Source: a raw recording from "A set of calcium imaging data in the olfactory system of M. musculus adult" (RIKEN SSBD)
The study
The collection holds in vivo two-photon GCaMP recordings of sensory neurons, their axon terminals in glomeruli, and mitral/tufted cells, comparing activity during nasal airflow (natural breathing, artificial sniffing or continuous flow) and during odors at several dilutions.

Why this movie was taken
It is one trial of a series with acetophenone or guaiacol under periodic or continuous airflow. Here the label is read as acetophenone 1:100 with periodic airflow, one artificial sniff per 0.6 s. The signal is thought to come from mitral/tufted cell dendrites in glomeruli (inferred); the GCaMP variant is not recorded. Both panels show the same 509 x 24 µm strip. Top, gray: fluorescence. Bottom: dF/F against the mean of 47-52 s; black no change, red +30%, yellow +80%, white +150% or more, blue -25%, cyan -50%. There are 207 frames, 0.106 s apart, each the mean of 3 scans, covering 47.0-68.8 s of a 76 s recording. Odor times are not recorded; onset near 54 s is inferred from other sampled trials of the series. There is no breathing trace and no motion or bleaching correction. The recording was not chosen for what it shows and may be uneventful.

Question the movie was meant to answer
Does fluorescence in this strip change with the sniff cycle or around the presumed odor time, and if so where, when and in which direction?

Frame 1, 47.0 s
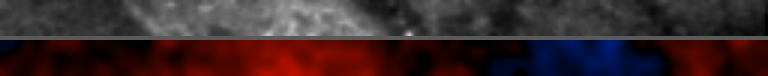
In the olfactory bulb, sensory axons expressing one odorant receptor converge on each glomerulus and release glutamate onto mitral and tufted cell dendrites. Periglomerular and short-axon cells adjust that transfer, mostly through inhibition. Calcium entering the excited dendrites brightens GCaMP, which here probably fills the mitral/tufted tufts. In other work, airflow alone can drive this circuit: about half of glomeruli receive airflow-evoked sensory input, and sensitivity to airflow varies with the receptor (reviewed in PMC13116878), so each artificial sniff may deliver a pulse of input even in clean air. This trial asks whether 0.6 s sniffs pace the dendrites, and whether acetophenone, presumably arriving near 54 s, adds to, masks or suppresses that rhythm.

The strip crosses a brightly labelled stretch of neuropil about 170 µm wide, probably one large glomerulus or two abutting ones, separated by a dim gap from fainter neuropil. Before the presumed odor, the territories already differ: calcium in the bright neuropil sits about 10-20% above its own 47-52 s mean, while a patch of the fainter neuropil sits slightly below its mean. They may be at different phases of the sniff cycle, or fluctuating spontaneously; tissue movement could also contribute. One frame cannot show a rhythm, and resting brightness partly reflects indicator expression.

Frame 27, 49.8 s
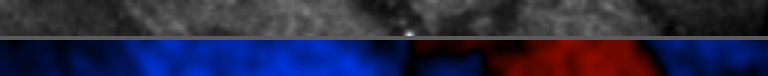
Before the presumed odor, calcium in the bright neuropil rises and falls about every 0.6 s, probably because each airflow pulse recruits its dendrites. It peaks 15-25% above its mean at 47.1, 47.7, 48.3, 48.9 and 49.5 s, and falls 22-27% below between them. This regularity at the nominal sniff interval makes pacing by airflow much more likely than spontaneous fluctuation. The neuropil flanking the bright territory on the side away from the gap pulses in step with it, but only by about 5%.

The fainter neuropil runs nearly opposite, raised 7-13% at 47.4, 48.0 and 49.8 s when the bright territory is low. The far edge beyond it peaks about 0.15 s after this neighbour, between the two. These glomeruli probably differ in input timing, or periglomerular and short-axon inhibition delays or suppresses some of them; calcium alone cannot separate these. Their outlines and the small bright spot in the gap stay put, which argues against sideways movement, though focus shifts remain possible.

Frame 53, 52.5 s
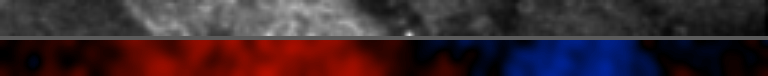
Before the presumed odor, the glomerular dendrites keep cycling in a repeatable order, which strengthens the case that airflow paces them. Calcium in the bright neuropil is about 15% above its mean at 50.2, 50.7 and 52.5 s and below it at 51.1, 51.6 and 52.1 s. Its peaks stay at 15-20% and its troughs at 20-27% below, as in the earlier cycles. In companion trials of this field with continuous airflow, the 0.6 s rhythm is absent before odor, as pacing by airflow predicts.

The fainter neuropil peaks near 51.6 and 52.2 s, when the bright territory is lowest. The far edge rises at 51.1 s, about 0.15 s later in the cycle, when the fainter neuropil is nearly back to its mean. This staggered sequence fits different input latencies or local inhibition better than one shared brightness change. Without a flow trace, it is unclear which glomerulus responds first to each pulse.

The dips need not mean inhibition below rest, because the reference mean includes the peaks. Probably they are mostly calcium decaying between sniffs.

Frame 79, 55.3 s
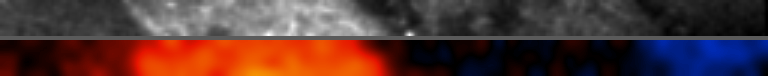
The bright glomerular dendrites keep their airflow rhythm until about 55.2 s, then start a much stronger response, over a second after the presumed odor time. Through 54.9 s their calcium still swings between 14-19% above its mean and 22-25% below, including an ordinary trough at 53.5 s. At 55.3 s it stands about 40% above the mean, and 50% in places, the strongest signal so far, at a moment when the earlier cycles predict a trough.

That early, large rise fits odor adding excitation, or advancing its timing, on top of the mechanical drive, though one frame cannot separate them. The fainter neuropil is near its mean, probably just past an ordinary small peak.

The far edge, raised 11-14% at 52.9, 53.5, 54.2 and 54.7 s, is about 12% below its mean at 55.0-55.3 s, just when its next rise is due. It may be losing sensory input, be laterally inhibited through short-axon cells, or simply be delayed. Its resting light is dim, and detector background in the ratio makes the real dip larger than this.

The unbroken rhythm up to this point suggests that airflow stayed regular and that odor reached the nose nearer 55 than 54 s.

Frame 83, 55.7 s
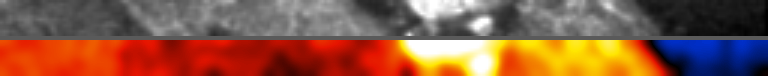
The dendrites are now responding in a sequence of strong, staggered excitation, probably to odor-laden airflow. Calcium in the bright neuropil peaks about 90% above its mean at 55.4-55.5 s, then falls to roughly 20% by 55.7 s. Earlier cycles predict a peak near 55.5 s, so this is an amplified airflow pulse arriving about 0.1 s early, as stronger sensory drive could produce. The flank away from the gap, which barely pulsed before, jumps from 7% to 35-40% in step with it and then stays up.

Within about 0.2 s, the gap reveals active tissue: a rounded body about 15 µm across, probably a juxtaglomerular or external tufted cell, and a larger patch, perhaps dendritic tuft. Both reach about 150% or more and stay high, though low resting fluorescence may inflate this ratio. The fainter neuropil climbs more slowly to about 65-70%, its usual later phase, now amplified.

These opposing time courses argue against a shared focus shift. The far edge skips the peak due near 55.3 s and stays 12-15% low throughout, making suppression more plausible than phase alone, though a delayed response remains possible.

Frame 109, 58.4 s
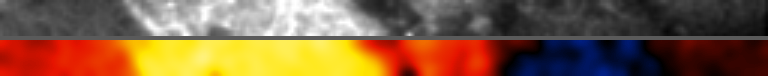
During presumed acetophenone delivery, the bright glomerular dendrites stay locked to the airflow with a stronger and earlier pulse. Their calcium reaches 95-100% above its mean every 0.6 s, about 0.09 s earlier in the cycle than before odor, while the fainter neuropil advances by about 0.05 s. Stronger drive could advance spiking, though a small change in flow timing could shift both. The troughs now stop near the mean instead of 20-25% below, so either steady excitation is added or calcium from larger pulses does not fully clear.

The fainter neuropil still peaks in the opposite part of the cycle, less strongly at each early sniff: from 67% (55.7 s) to about 48% (57.5 s). The gap's patch and rounded body also pulse with every sniff while their response fades; the patch's peaks average about 110% at 55.6 s, 75% at 56.8 s and 55% at 58.1 s, and its 35% at 58.4 s is a sniff trough. This fading, while the bright territory holds, is probably receptor adaptation, presynaptic inhibition or local interneurons. The flank stays 25-45% up.

The far edge remains low until 56.2 s, rises slightly at 56.4 s, then pulses to about 25% from 57.0 s. This supports transient suppression followed by recovery or delayed excitation, rather than a fixed phase difference.

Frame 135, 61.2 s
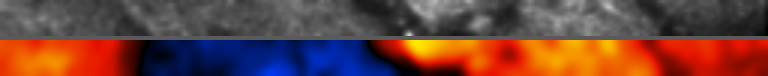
Airflow pulses still pace the bright glomerulus's dendrites during presumed acetophenone delivery, with no visible fading. Calcium reaches 93-100% above its mean at every sniff, as at 58.4, 60.2 and 60.8 s, all at one phase. Its troughs stay close to the mean, from 3% above to 6% below, well above the pre-odor troughs; only the last fall, after the 60.8 s peak, goes lower, to 12% below at 61.2 s. Odor therefore raises both the pulses and the level between them.

The fainter neuropil runs in antiphase, about 40-50% up when the bright territory is low and slightly below its mean at the bright peaks. The gap's patch also cycles, from about 25% to 45-50% on average and up to about 70% in its most active part, well below its onset response. Different input latencies or inhibition between glomeruli could produce this alternation.

The neuropil flanking the bright glomerulus on the side away from the gap stays 25-45% up, suggesting sustained excitation, with weak pulses that now oppose the bright territory. The far edge no longer dips below its mean and pulses to 25-35%, so its early suppression was transient.

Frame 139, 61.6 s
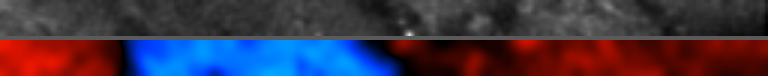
The bright glomerulus's dendrites miss an airflow pulse. Earlier peaks at 60.2 and 60.8 s predict another near 61.4 s, but their calcium keeps sinking, from about 12% below its mean to 35% below by 61.6 s, already lower than any pre-odor trough. The decline slows as it goes, as expected if calcium is being cleared with no new input.

The fainter neuropil falls from about 50% above its mean to near zero at 61.5 s, then starts up again, and the far edge peaks at 61.3 s. Both keep their sniff timing, so airflow probably continued and the loss of drive is confined to the bright glomerulus. The gap's patch drops from about 40% to near its mean, and both outer territories weaken but stay raised. The small bright spot in the gap holds steady, arguing against a general loss of focus.

Odor has probably just ended. In a repeat of this trial and in guaiacol trials of the same field, this glomerulus makes a similar dip as its odor pulses stop; under continuous airflow it falls about 30% below its pre-odor level. So the pause is more likely suppression after odor, by receptor adaptation, presynaptic inhibition or local interneurons, than a skipped sniff.

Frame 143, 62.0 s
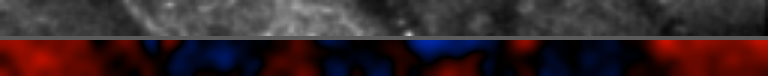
The bright glomerulus's dendrites are being driven again, after their missed pulse. Their calcium drifts down to about 40% below its mean by 61.8 s, then climbs back to the mean within roughly 0.2 s, the slow clearance and abrupt rise expected of renewed pulsed input. At 62.0 s, where the earlier peaks predict another, it is still well short of the odor pulses, though perhaps still rising.

Meanwhile the fainter neuropil swings to about 35% at 61.7-61.8 s, roughly one sniff after its 61.2 s peak, and returns near its mean. Its unbroken timing again places the loss of drive in the bright glomerulus itself, through inhibition or adaptation, although altered airflow could affect glomeruli differently.

The gap's patch does not rebound, staying at or slightly below its mean, so acetophenone's excitation there has probably ended. Both outer territories still pulse, reaching about 30%, perhaps with lingering excitation.

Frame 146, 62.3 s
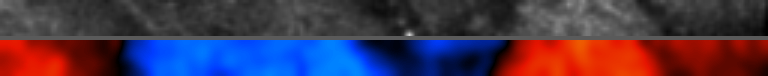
The bright glomerulus's dendrites have received only a weak pulse. Their calcium peaks at its mean at 62.0 s, slips a few percent below by 62.1 s, then falls to about 30% below by 62.3 s. The peak kept its expected sniff phase but fell short of even the 15-25% pulses before odor.

Meanwhile the fainter neuropil, near its mean until 62.1 s, climbs to about 35%, one sniff after its last peak and just as high, though less than its 50% during presumed odor. Airflow therefore still drives that neighbour, which points to local adaptation, presynaptic inhibition or interneuron suppression in the bright glomerulus, probably after odor. The gap's patch slips to about 10% low, consistent with its excitation having ended.

The bright territory's fall is about as fast as the falls that follow its other pulses, so passive calcium clearance can account for it without added inhibition. The gap's steady bright spot and the unmoved outlines argue against a large focus shift.

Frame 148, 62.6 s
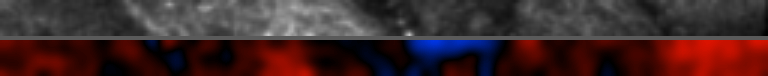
The bright glomerulus's dendrites receive another airflow pulse, on time and slightly stronger than the last. Their calcium stays about 30% below its mean through 62.5 s, then by 62.6 s jumps to about 5-10% above, more in one patch. That fits the sniff phase of the 60.8 and 62.0 s pulses, so the circuit still follows airflow. Its gain is probably recovering after the missed pulse, although this frame may not catch the peak.

The pulse comes last in a staggered sequence. The fainter neuropil falls from about 35% to 5% above its mean, while the far edge rises to about 30% at 62.5 s and then declines. The far edge was also raised at nearly this phase at 51.1 and 53.5 s, so it has probably regained close to its pre-odor timing.

The gap's patch stays below its mean, by 5-10% on average and up to about 20% in the part that responded most, with no sign of renewed odor excitation. So abrupt a jump is consistent with synchronous input; a small focus movement could exaggerate it, but the tissue shows no matching sideways shift.

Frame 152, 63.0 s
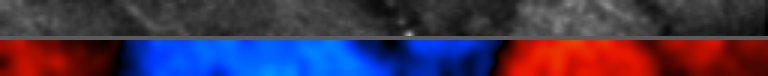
The bright glomerulus's dendrites complete a full airflow cycle, and their pulse is back near its pre-odor size. Calcium peaks about 20% above its mean at 62.7 s, so 62.6 s caught the rise. That supports recovery of local gain after the weak pulse at 62.0 s, without the 95% pulses seen during presumed odor.

Calcium then falls through the mean to about 30% below it by 63.0 s, with the last step smaller than the one before, as clearance toward a floor should give. The diagonal fibre at the border dims in place, which limits sideways movement, though not a small depth shift.

The fainter neuropil runs opposite, from about 5% below its mean at 62.7 s to 30% above at 63.0 s. The far edge dips to near its mean at 62.8-62.9 s, then begins rising after its neighbour, keeping the staggered order. The gap's patch sinks from 5% to 15% low as the bright territory falls, a weak swing that could be its own sniff response or out-of-focus light from its neighbour.

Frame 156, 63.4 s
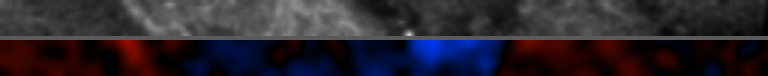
The bright glomerulus's dendrites take another airflow pulse on time, and its size confirms that gain is back to at least the pre-odor level. Calcium climbs from 30% below its mean to about 20% above by 63.2 s, holds through 63.3 s, then falls to about the mean by 63.4 s. The diagonal fibre at the border sits higher through the whole cycle, about 14% low at the trough and 25% up at the peak, so it probably keeps some after-odor calcium while pulsing at the same time.

The fainter neuropil runs opposite, dropping from about 30% above its mean to 5% below by 63.3 s, then starting up again. The far edge peaks at 63.1 s, just after this neighbour, so the staggered order holds. The outer flank next to the bright territory falls nearly to its mean between pulses, so its sustained excitation is fading. The gap's patch rises from 15% to 5% low with the bright pulse and sinks again.

Fine dendritic texture sharpens as the bright territory rises. Active dendrites brightening against steadier haze would do this; sniff-locked depth movement could add to it.

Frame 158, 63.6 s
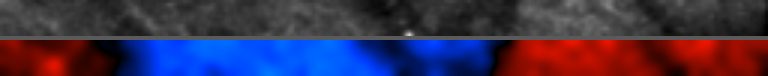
The bright glomerulus's dendrites end another airflow pulse, and their calcium falls from about the mean to 20% below it within 0.1 s, then to about 30% below by 63.6 s. The second step is smaller, as expected when calcium clears toward a floor after input stops. This course resembles the falls after earlier pulses, so clearance can account for it. Fine dendritic texture fades with it, as dimming dendrites would against steady background, although a small depth shift may contribute.

The fainter neuropil climbs to about 25% above its mean by 63.5 s and holds there. The far edge follows about 0.1 s later, reaching about 20%, so the staggered order survives. These levels nearly repeat those at 63.0 s, one sniff earlier, suggesting an almost steady airflow-paced state after presumed odor.

The outer flank rises to about 12%, so its fading excitation still comes in pulses opposite to the bright territory. The gap's patch stays about 15% low.

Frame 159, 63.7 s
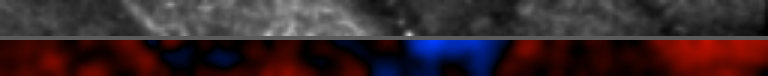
The bright glomerulus's dendrites are recruited by the next airflow pulse, about one sniff after the 63.2 s rise. Across most of the territory, calcium jumps within 0.1 s from about 30% below its mean to within roughly 10% either side of it, so this frame probably catches the upstroke rather than the peak. In other work, shared sensory input, spilled glutamate and electrical coupling synchronise the mitral and tufted cells of one glomerulus, which could explain so broad a rise. Fine dendritic texture and the diagonal fibre sharpen with it, so a small depth shift may still enlarge the step.

The fainter neuropil has passed its peak, dropping from about 22% to 5% above its mean, while the far edge beyond it stays at 15-20%. The staggered order therefore holds for another sniff. The outer flank weakens to about 7%, again opposing the bright territory. The gap's patch edges up from 15% to 10% low, at most a weak response to airflow.

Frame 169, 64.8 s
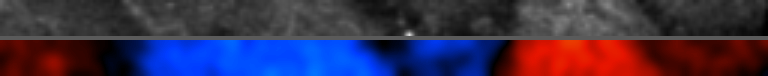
The bright glomerulus's dendrites complete two more airflow pulses on schedule, both larger than those before odor. Calcium is about 25% above its mean at 63.8 s and 25% below at 64.1 s, then nearly 30% above at 64.5 s and 27% below by 64.8 s. The 0.6 s spacing supports continued airflow pacing.

The fainter neuropil alternates with it, about 27% up at 64.1 s and 28% at 64.8 s, and slightly low at each bright peak. At 64.8 s the far edge has risen only about 10%, consistent with lagging its neighbour. The outer flank also pulses weakly opposite the bright territory.

The bright territory's troughs are now back at their pre-odor depth, while its peaks exceed the pre-odor 15-20%. The glomerulus has thus passed from suppression to a slightly stronger airflow response, perhaps as its inhibition lifts or sensory gain recovers. The gap's patch stays 5-15% low, with a weak swing in step with the bright pulses. After-odor suppression is the likelier reason, since companion trials show the same dip; local bleaching may contribute.

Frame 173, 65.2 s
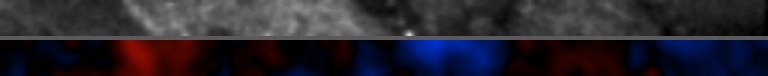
The bright glomerulus's dendrites complete another airflow pulse on schedule, about one sniff after the 64.5 s peak. Calcium climbs from about 27% below its mean to 25% above within about 0.2 s, holds for one more sample, then drops to near the mean by 65.2 s. The diagonal fibre stays about 15% up, as at 63.4 s; it rises and falls together with the adjoining dendrites but from a higher level, so it probably keeps extra calcium after odor rather than clearing each pulse late. Fine texture again sharpens and fades with the pulse, so a small depth shift may enlarge it.

The fainter neuropil falls from about 28% above its mean to 10% below, then begins rising as the bright territory declines. The far edge peaks at 64.9 s, about 0.1 s behind this neighbour, preserving the staggered order. Its peak is now only about 15%, against 30% at 62.5 s, and it sinks about 5% below its mean, so lingering excitation there is fading. The gap's patch rises from about 14% to 6% low with the bright pulse, then returns to 10% low.

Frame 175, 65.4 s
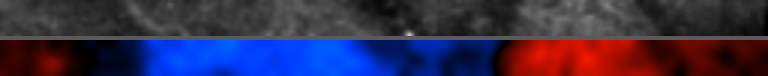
The bright glomerulus's dendrites finish another airflow pulse, and the network returns to the trough state of one sniff earlier, at 64.8 s. Their calcium drops from near its mean to about 20% below within 0.1 s, then eases to 26% below. As at 63.6 s, this slowing is what clearance toward a floor should produce once input stops. The upper part of the diagonal fibre falls in the same frames and by a similar amount, but stays 15-20 points higher, so it carries extra calcium rather than lagging.

The fainter neuropil jumps from near its mean to about 24% above, then holds. The far edge climbs more gradually, from about 5% below to 8% above, keeping its lag, and the outer flank rises by about 5%, more in one patch. Fine texture sharpens in the fainter neuropil as it fades in the bright territory. Calcium rising and falling in fine dendrites would look like this, though a sniff-locked tilt or depth shift could still contribute to their alternation. The gap's patch remains about 10% low, without a clear pulse.

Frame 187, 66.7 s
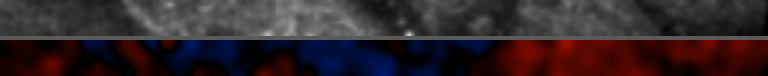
The bright glomerulus's dendrites keep following the airflow, with two more full pulses and the start of a third. Calcium reaches about 27-30% above its mean at 65.6 and 66.3 s and falls about 25% below it between them. At 66.7 s it lies close to the mean, and because it was 27% low at 66.6 s, this is the next upstroke. Peaks therefore remain about 10 points above the pre-odor level, with no return of the 95% odor pulses.

As the bright territory declines at 65.8 and 66.5 s, the fainter neuropil is already 12-20% up while the far edge is still slightly low. Both are raised about 0.2 s later. The outer flank, now pulsing by only a few percent, rises late too, so I refine my earlier description: it shares the far edge's delay rather than simply opposing the bright territory. Before odor this flank pulsed with the bright territory, so different inputs may now dominate its faint rhythm.

The gap's patch is nearer its mean, a possible weak recovery.

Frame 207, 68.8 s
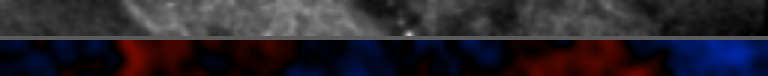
The bright glomerulus's dendrites remain locked to airflow through the end of the recording. Their calcium is 25-30% above its mean at 67.4 and 68.1 s and about 25% below at 67.7 s. States three sniffs apart closely match: the late rise at 66.7 recurs at 68.5 s, and the early fall, with the diagonal fibre still raised, at 67.0 and again at 68.8 s.

The fainter neuropil still alternates, from about 27% up at 67.7 s to 11% low at 68.1 s. The far edge weakens to about 10% low at 68.8 s, and its peaks have shrunk, so its drive or baseline is probably sinking. The gap's patch reaches about 5% up at 68.5 s, extending its recovery from the after-odor low and arguing that this low was not just bleaching.

Overall, airflow probably paces these glomeruli at different phases. Presumed odor temporarily enlarges and advances the pulses in the bright glomerulus, strongly excites the flank and gap, and briefly suppresses the far edge. Suppression of the bright glomerulus and the gap follows. Fine texture still fades at the bright territory's trough, so sniff-locked depth movement may add a little to the rhythm's amplitude.

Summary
Sensory axons excite mitral/tufted dendrites within each glomerulus, and local interneurons shape that transfer. Calcium entry then brightens GCaMP, here probably in the dendritic tufts. From 47.0 to 55.2 s, calcium in the bright glomerulus rose 15-25% above its mean and fell 20-27% below it every 0.6 s, while the fainter neuropil alternated with it and the far edge peaked in between.

From 55.3 s the bright glomerulus gave ten pulses of 90-100%, about 0.1 s earlier in the cycle, with troughs near the mean, until 60.8 s. The outer flank jumped to about 40% and stayed up. The gap's patch and rounded cell body reached about 150% at 55.6 s, then faded while pulsing, and the far edge skipped its pulse before recovering. The bright glomerulus missed a pulse near 61.4 s and had a weak one at 62.0 s, while its neighbour kept pulsing. From 62.7 s to the end it gave pulses of 20-30%, with troughs 24-30% below the mean. The gap's patch stayed low until about 66 s, then recovered.

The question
Largely yes. Fluorescence follows the nominal sniff cycle in both directions: the bright glomerulus rises as the fainter neuropil falls (47.0, 62.6-65.4, 67.7-68.1 s). Companion trials with continuous airflow lack this rhythm before and after odor, so airflow very probably paces it. Around presumed odor the main changes are increases: larger, earlier bright-glomerulus pulses (55.4-60.8 s), amplified pulses in the fainter neuropil, sustained excitation of the flank and a strong transient in the gap. The far edge first falls by 12-15% (55.0-56.2 s), then pulses to 25-35% from 57.0 s. The first change comes at about 55.2 s, about one sniff later than in the companion trials (about 54.6 s). Without recorded valve times or flow, odor as the cause and the exact sniff phase remain inferred. Fine texture fades at bright-glomerulus troughs, but it also fades after odor under continuous airflow, and a bright spot in the gap does not vary with the sniff. Depth movement is therefore probably a small part of the rhythm.

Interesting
1. The bright glomerulus lost one pulse and weakened the next (61.4-62.0 s) while its neighbour cycled. A repeat and both guaiacol trials show a similar dip, and under continuous airflow it falls about 30% below its pre-odor level. I am confident of suppression after odor, unsure of the cause: receptor adaptation, presynaptic inhibition or interneurons. Imaging sensory terminals, then GABA-B block, would separate these.

2. The gap's tissue responded strongly at 55.6 s, barely pulsed with airflow before odor, and stayed 5-15% low for several seconds afterwards. The repeat shows the same low and its recovery, so suppression is likelier than bleaching. Low resting signal makes the sizes uncertain; cell-type-specific GCaMP would help.

3. The far edge skipped about two airflow pulses while other territories were excited, then became more active than before odor. A repeat shows the same dip, and so, more briefly, does continuous airflow, so it is not only a sniff-phase shift. Lateral inhibition through short-axon cells is possible. In other work, suppressed mitral/tufted calcium nearly always came with reduced glutamate input (PMC8059884), so reduced sensory drive is at least as likely. Glutamate imaging here, or silencing short-axon cells, would decide.

